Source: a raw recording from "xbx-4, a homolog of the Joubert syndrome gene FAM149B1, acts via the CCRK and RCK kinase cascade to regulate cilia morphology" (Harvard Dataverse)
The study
The authors study XBX-4, the worm homolog of the Joubert syndrome protein FAM149B1, in sensory cilia. The deposit holds time-lapses of GFP-tagged XBX-4 in amphid and AWA cilia (head) and phasmid cilia (tail), in wild type and in mutants of dyf-18, which encodes the worm CCRK kinase.

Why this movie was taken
It is one of many recordings collected for kymographs and particle velocity measurements. All deposited recordings are included, also those filed as not moving or discarded, so movement should not be assumed. This one shows a live wild-type tail at the phasmid cilia, one 488 nm channel; grey is XBX-4::GFP, expressed from the xbx-4 promoter (promoter and tag order inferred from the file name). Dendrites and autofluorescence may also appear. Single plane, 512 x 512 px, 0.133 µm per pixel, 340 frames 0.301 s apart, 0 to 102.0 s. No stimulus recorded; age, immobilisation and orientation unknown. Fixed contrast, gamma 0.5, light smoothing, no bleach correction; the brightest spots may clip. The stack appears motion-aligned, so shifting black edges and whole-image jumps or rotations can be artefacts.

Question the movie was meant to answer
Where is XBX-4::GFP in wild-type phasmid cilia, and does any of it move along them, in which direction and how fast?

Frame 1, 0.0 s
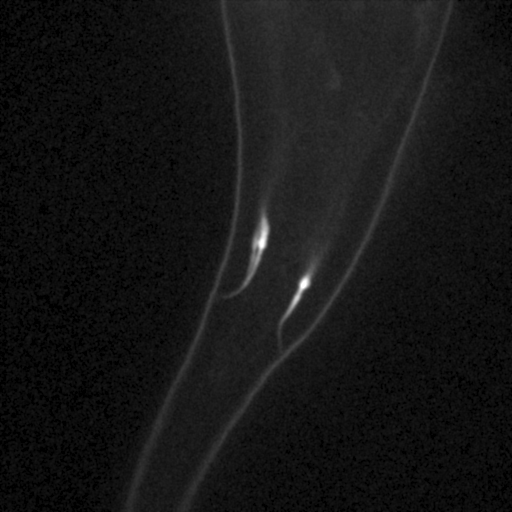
The phasmids are paired chemosensory organs in the worm's tail. On each side, the PHA and PHB dendrites end in cilia that pass through a glial channel to an opening in the cuticle. In other studies, these cilia have a base and transition zone, a middle segment of doublet microtubules and a thinner distal segment of singlets. Kinesin-II and OSM-3 carry intraflagellar transport (IFT) trains outward at about 0.7 µm/s in the middle segment and faster distally, and dynein returns them. The movie asks whether XBX-4 rides such trains, enters by diffusion or stays put. The wild-type pattern is the reference for mutants lacking the kinase DYF-18.

Here both phasmids carry XBX-4::GFP, most strongly around the ciliary bases, with only a faint haze in the dendrites. In one organ two strands separate, probably PHA and PHB, with bright swellings at staggered levels; in the other they appear to overlap. XBX-4 extends about 9–10 µm from the brightest basal spots to thin ends near the cuticle. The dimmer ends probably are distal segments, though their smaller volume, curvature out of focus or less XBX-4 could each explain the drop. XBX-4 is therefore inside the cilia, but one frame cannot show whether it moves.

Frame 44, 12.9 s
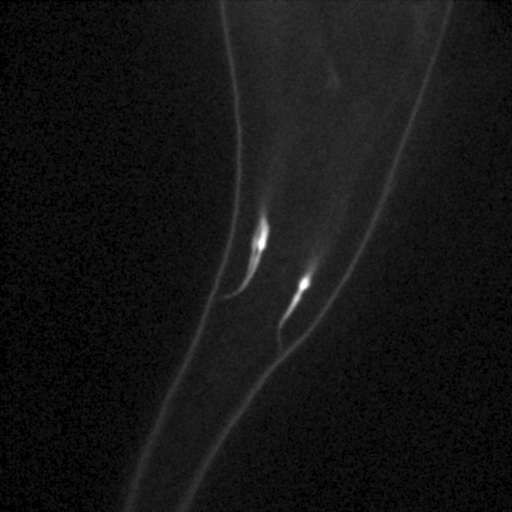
Both phasmids hold a steady overall distribution of XBX-4 while some of it travels outward along the cilia. Over 12.9 s it stays concentrated at the ciliary bases, continues into the brighter proximal shafts and remains weak in the thin distal ends. Along the shaft of the organ with overlapping cilia, however, a patch roughly a tenth brighter than its surroundings moves about 4.5 µm toward the tip between 4.5 and 8.7 s, at about 0.9 µm/s, and a weaker one follows from about 10 s. No return movement stands out. The distal ends vary too little against their faintness to suggest growth.

This speed is close to the 0.79 µm/s reported for an IFT-dynein light chain moving outward in the middle segment of phasmid cilia (PMC3112216), so XBX-4 probably rides IFT trains as cargo or as a train component. Successive trains can enter while the profile stays the same, provided XBX-4 returns by weak trains or diffusion. The persistent basal pool is probably XBX-4 retained or queued there, as IFT proteins form a diffusive pool at the phasmid ciliary base (PMC11043347), though whether it feeds the shaft is not shown.

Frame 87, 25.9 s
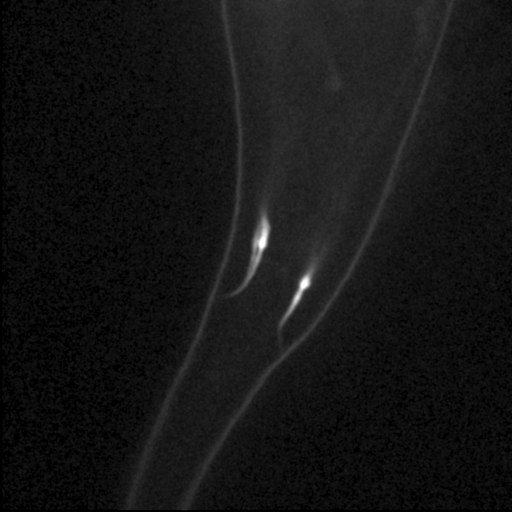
Both phasmids still hold most of their XBX-4 at the ciliary bases, with less along the shafts and little in the distal ends, while XBX-4 keeps moving outward. In the organ with two strands, faint patches run toward the tip at about 0.7 and 0.8 µm/s between 15 and 26 s, again within the range of outward IFT. The base-to-tip gradient has now lasted about 26 s, longer than one outward trip at these speeds, so entry must be roughly matched by return. No inward patch stands out, which leaves weak trains or diffusion as possible return routes.

Between about 16 and 20 s both organs flicker at their bases and their distal ends become slightly fainter together. A small focus shift explains such a shared change better than axoneme shortening or loss of XBX-4 from both tips, and it is probably why the curved distal end now fades just short of the cuticle.

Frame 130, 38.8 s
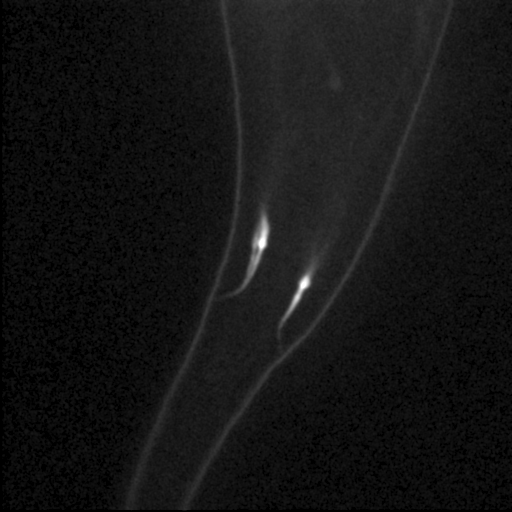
XBX-4 keeps the same base-heavy distribution in both phasmids, so the basal pool neither visibly drains nor builds up over nearly 39 s. Some XBX-4 still moves outward along the proximal shafts, at about 0.6–0.7 µm/s: a patch in each organ leaves the region just beyond the base at around 26–28 s and can be followed for 3–4 µm. Both are weak, and no return movement can be separated from noise. The two strands in one organ still run side by side below their swellings and merge toward the tip, as expected if PHA and PHB cilia converge in a shared glial channel.

The distal ends change little. Each is at times traceable to the cuticle and at times just short of it, but the differences last only moments and are about as large as the noise in such faint ends. They give no evidence that the axonemes grow or shrink, or that XBX-4 arrives at one tip as it leaves the other.

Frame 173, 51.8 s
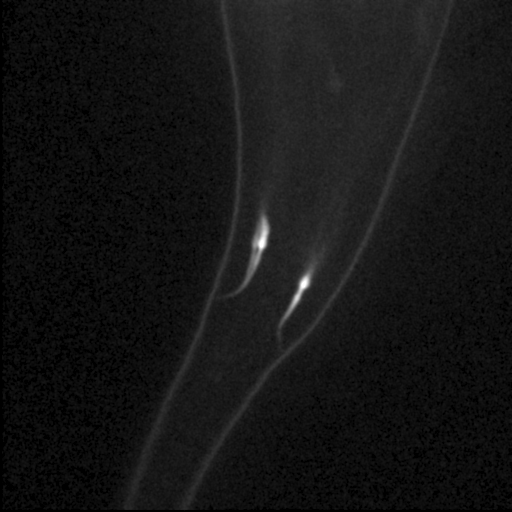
Both phasmids still keep most XBX-4 at the ciliary bases, with a proximal shaft pool and weak distal ends, now halfway through the recording. In the organ with two strands, one clear patch of XBX-4, about 15% brighter than its surroundings, moves some 3 µm along a shaft between 45.8 and 49.1 s, at about 0.65 µm/s and toward the tip. This fits cargo on an IFT train. Basal and shaft signal in both organs is 5–10% lower than at 38.8 s. Autofluorescence of the cuticle and body fades too, so photobleaching probably explains much of the loss.

In the other organ, XBX-4 narrows to a neck just over 1 µm beyond the basal swelling, then forms a stronger stretch along the proximal shaft. That stretch has been there from the start and stays in place. The neck is probably the transition zone, which spans roughly the first micrometre of phasmid cilia (PMC11043347), with a basal pool on one side and axoneme-associated protein on the other. The steady stretch could be anchored XBX-4 or the summed signal of many overlapping trains.

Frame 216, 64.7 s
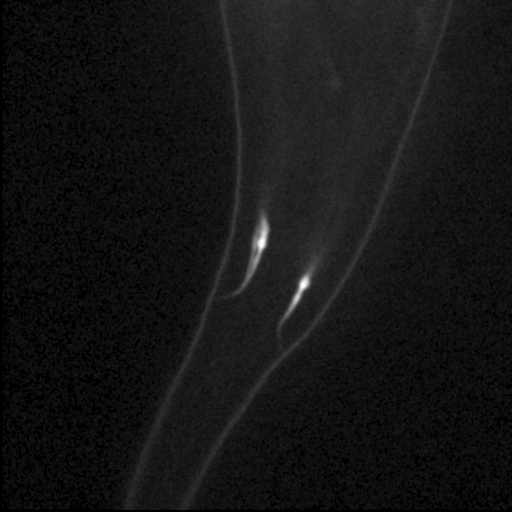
Both phasmids still hold XBX-4 in the same base-heavy gradient after nearly 65 s. The basal swellings, the neck and the stronger proximal stretch all stay in place, yet XBX-4 keeps moving through the shaft of the organ with two strands. There, patches run outward at about 1 µm/s, the clearest over some 4 µm from about 56 to 60 s. The gradient is therefore crossed by outward traffic, though part of it may also be anchored. No inward patch stands out.

Basal and proximal XBX-4 is again slightly dimmer, now by similar amounts in both organs, without a matching gain distally. Gradual bleaching is the simplest cause, though focus may contribute. Fresh XBX-4 from the cell bodies, which lie farther forward in the lumbar ganglia, would probably diffuse down the dendrites too slowly to replace it within a minute.

In the other organ, the distal end remains traceable toward the cuticle but is fainter than at 51.8 s. Bleaching or slight focus drift probably explains this better than loss of XBX-4 from the tip.

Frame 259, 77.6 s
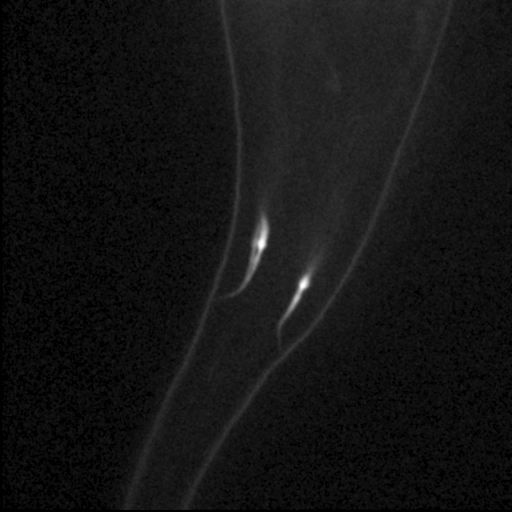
Both phasmids still hold XBX-4 mainly at the ciliary bases, and outward movement continues along the shafts of the organ with two strands. XBX-4 patches there advance at about 0.8–1 µm/s, one of them faintly over 4 µm between about 72 and 77 s, while no return movement stands out. In the organ with overlapping cilia, the basal swelling, neck and stronger proximal stretch all persist. The stretch is about a tenth dimmer than at 64.7 s, but the neck dims with it, so the two remain as distinct as before. Bleaching and a small focus change explain this better than XBX-4 leaving one part of the axoneme.

The PHA and PHB strands, if identified correctly, are still separate just below the swellings and converge distally. The distal ends remain weak, with no lasting XBX-4 accumulation at either tip, so whatever reaches the tips probably leaves again or is too little to see.

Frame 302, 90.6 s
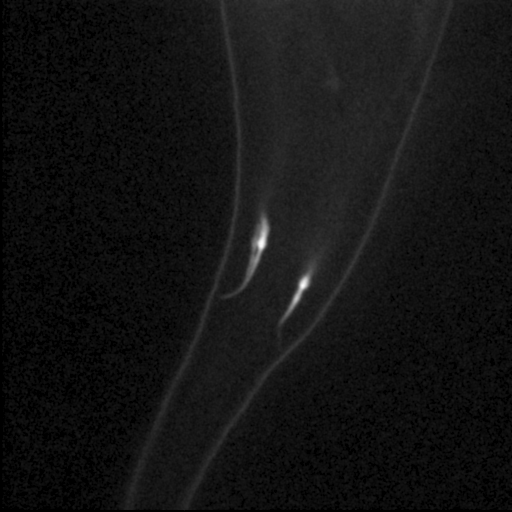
Both phasmids keep the same XBX-4 layout beyond 90 s, with a strong pool at the ciliary bases, less along the proximal shafts and little distally. XBX-4 still moves outward in the organ with two strands, where a patch travels about 5 µm along a shaft between 78.3 and 82.5 s at about 1.1 µm/s. This lies between the speeds reported for outward IFT in the middle and distal segments of phasmid cilia (PMC3112216). In the other organ, movement is too weak to distinguish from noise.

From about 80 s the basal signal of the organ with overlapping cilia steps up and down within single frames. XBX-4 could not fill and empty the base so fast by transport, so the tail is probably shifting slightly through the focal plane. The curved distal end of the other organ stops just short of the cuticle at 90.6 s while its neighbour's end grows a little fainter. With focus this unsteady, the apparent shortening is weak evidence for axoneme loss.

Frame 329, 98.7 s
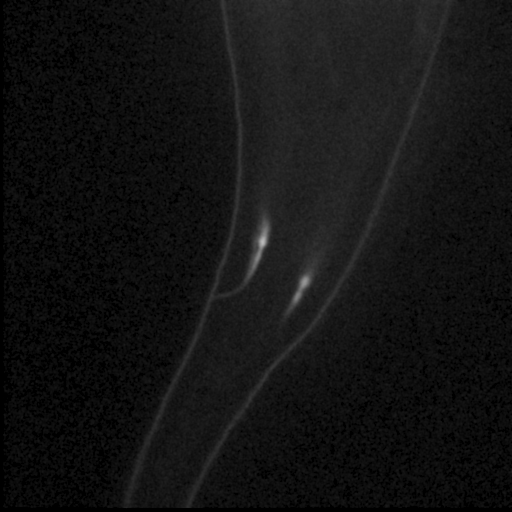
Both phasmids most likely keep their XBX-4 in place while the tail shifts through the focal plane. As the interval opens, an outward patch at about 1.2 µm/s finishes its run along a shaft in the two-strand organ. At about 92 s the base of the organ with overlapping cilia brightens sharply. Then, between 93.6 and 94.2 s, the basal signal falls by about half in that organ and by a quarter in the other, and the PHA and PHB strands blend into one. The first organ's shaft also halves and its distal end disappears, whereas the two-strand organ's shaft hardly changes and its curved end becomes clearer, reaching the cuticle by 98.7 s.

At the outward speeds seen earlier, a train would cover only about 0.5 µm in that step, and bleaching would be gradual. The opposite fates of the two tips fit a tail tilting through focus. A second abrupt loss begins at 98.7 s, this time in both bases and both shafts, and again suggests a focus shift.

The neck and stronger proximal stretch remain visible despite the blur. With the cilia defocused, XBX-4 movement can no longer be followed reliably after 94 s.

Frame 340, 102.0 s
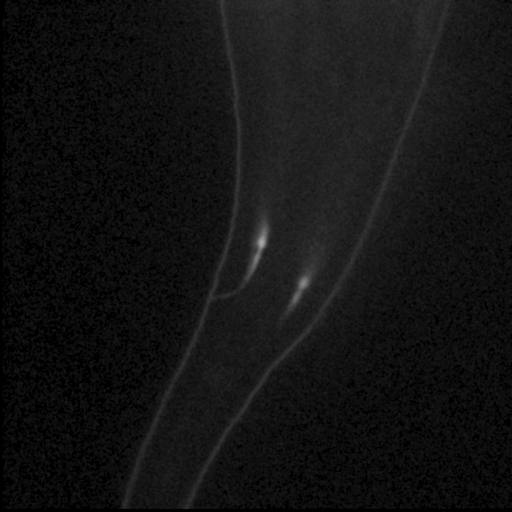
Both phasmids end the recording with XBX-4 still strongest at the ciliary bases, continuing into the proximal shafts and thinning toward the tips, but both organs are now much dimmer. Their bases and shafts fade further until about 99.0 s and then hold steady, which fits a tail that has left the focal plane better than XBX-4 leaving the cilia. The curved distal end still reaches the cuticle, while the other organ's end cannot be traced to it. In that organ the neck and proximal stretch are blurred but still distinguishable. Movement cannot be judged in these last 3 s.

Across 102 s, the movie supports a persistent basal pool and XBX-4 moving outward along the cilia at about 0.6–1.3 µm/s, mostly near 0.9 µm/s, as expected for protein on IFT trains. No return movement emerges, so XBX-4 may come back on weaker trains or by diffusion. Recovery after bleaching part of a shaft could show how much of the steady signal is anchored and how much exchanges.

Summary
Phasmid neurons sense chemicals through cilia that cross a glial channel to the cuticle. In other studies, kinesin-II and OSM-3 carry IFT trains outward along the axoneme and dynein returns them. Here both phasmids keep XBX-4::GFP concentrated at the ciliary bases, with less in the proximal shafts and little in the distal ends, from 0 to 102 s. The basal swellings stay in place. One organ shows two strands, probably PHA and PHB, converging toward the tip. Against this steady pattern, faint patches of XBX-4 repeatedly move outward along the shafts at about 0.6–1.3 µm/s, so XBX-4 probably rides IFT trains.

Signal in both organs dims gradually from about 40 s, most simply through bleaching, since cuticle and body autofluorescence fade too. Between 93.6 and 94.2 s both bases dim, the strands blend, and one distal end vanishes as the other becomes clearer, probably because the tail tilts out of focus. A second drop follows at 98.7–99.0 s. The lasting gradient probably combines a retained basal pool with continuing traffic.

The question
The movie answers most of it. XBX-4 is enriched at the ciliary base and present along the proximal shaft, with weaker signal into the distal end (clearest at 0.0 and 12.9 s). The assignment to transition zone or axonemal segments is inferred, because no second marker is present.

XBX-4 moves, and the movement that can be detected is outward. The clearest patches run at about 0.9 µm/s (4.5–8.7 s), 0.65 µm/s (45.8–49.1 s), 1.0 µm/s (55.7–59.6 s) and 1.1 µm/s (78.3–82.5 s), and the whole recording favours 0.9–1.0 µm/s. In phasmid cilia, an IFT-dynein light chain moves outward at 0.79 µm/s in the middle segment and 1.2 µm/s in the distal segment (PMC3112216). Two other wild-type recordings of this set also show outward movement, at about 0.6–0.9 µm/s.

No inward movement is established. Regular return trains carrying more than about 5% of the local shaft signal should have been visible, but weaker ones would be missed. The distal ends are too faint to measure movement, and nothing can be followed reliably after 94 s. How much XBX-4 is anchored remains unknown.

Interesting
1. XBX-4 moves outward without a detectable return (4.5–8.7, 45.8–49.1 s), while its steady level falls gradually along the shaft to low values by the bend, about 6 µm beyond the brightest basal spot. XBX-4 may leave trains along the middle segment and diffuse back. Confidence is high for outward movement, low for this return route, because weak inward trains and thin distal cilia would look similar. Co-imaging OSM-6 and bleaching the distal shaft would test it.

2. A neck separates the basal swelling from a stronger proximal stretch, clearest in the organ with overlapping cilia, just over 1 µm beyond the swelling (38.8, 51.8, 77.6 s). It may be the transition zone, limiting XBX-4 entry or holding less of it. Confidence is low to moderate: the neck persists until the tail defocuses, but no marker identifies it. Co-labelling MKS-5 and bleaching the shaft would test this.

3. In the two-strand organ, XBX-4 extends forward of the brightest spot as a broad swelling (0.0 s). This could be a periciliary pool, as IFT proteins form there (PMC11043347), or the second neuron's staggered base. Confidence is moderate that the pool exists, low on its identity. Expressing XBX-4 in PHA or PHB alone, with a basal body marker, would distinguish them.

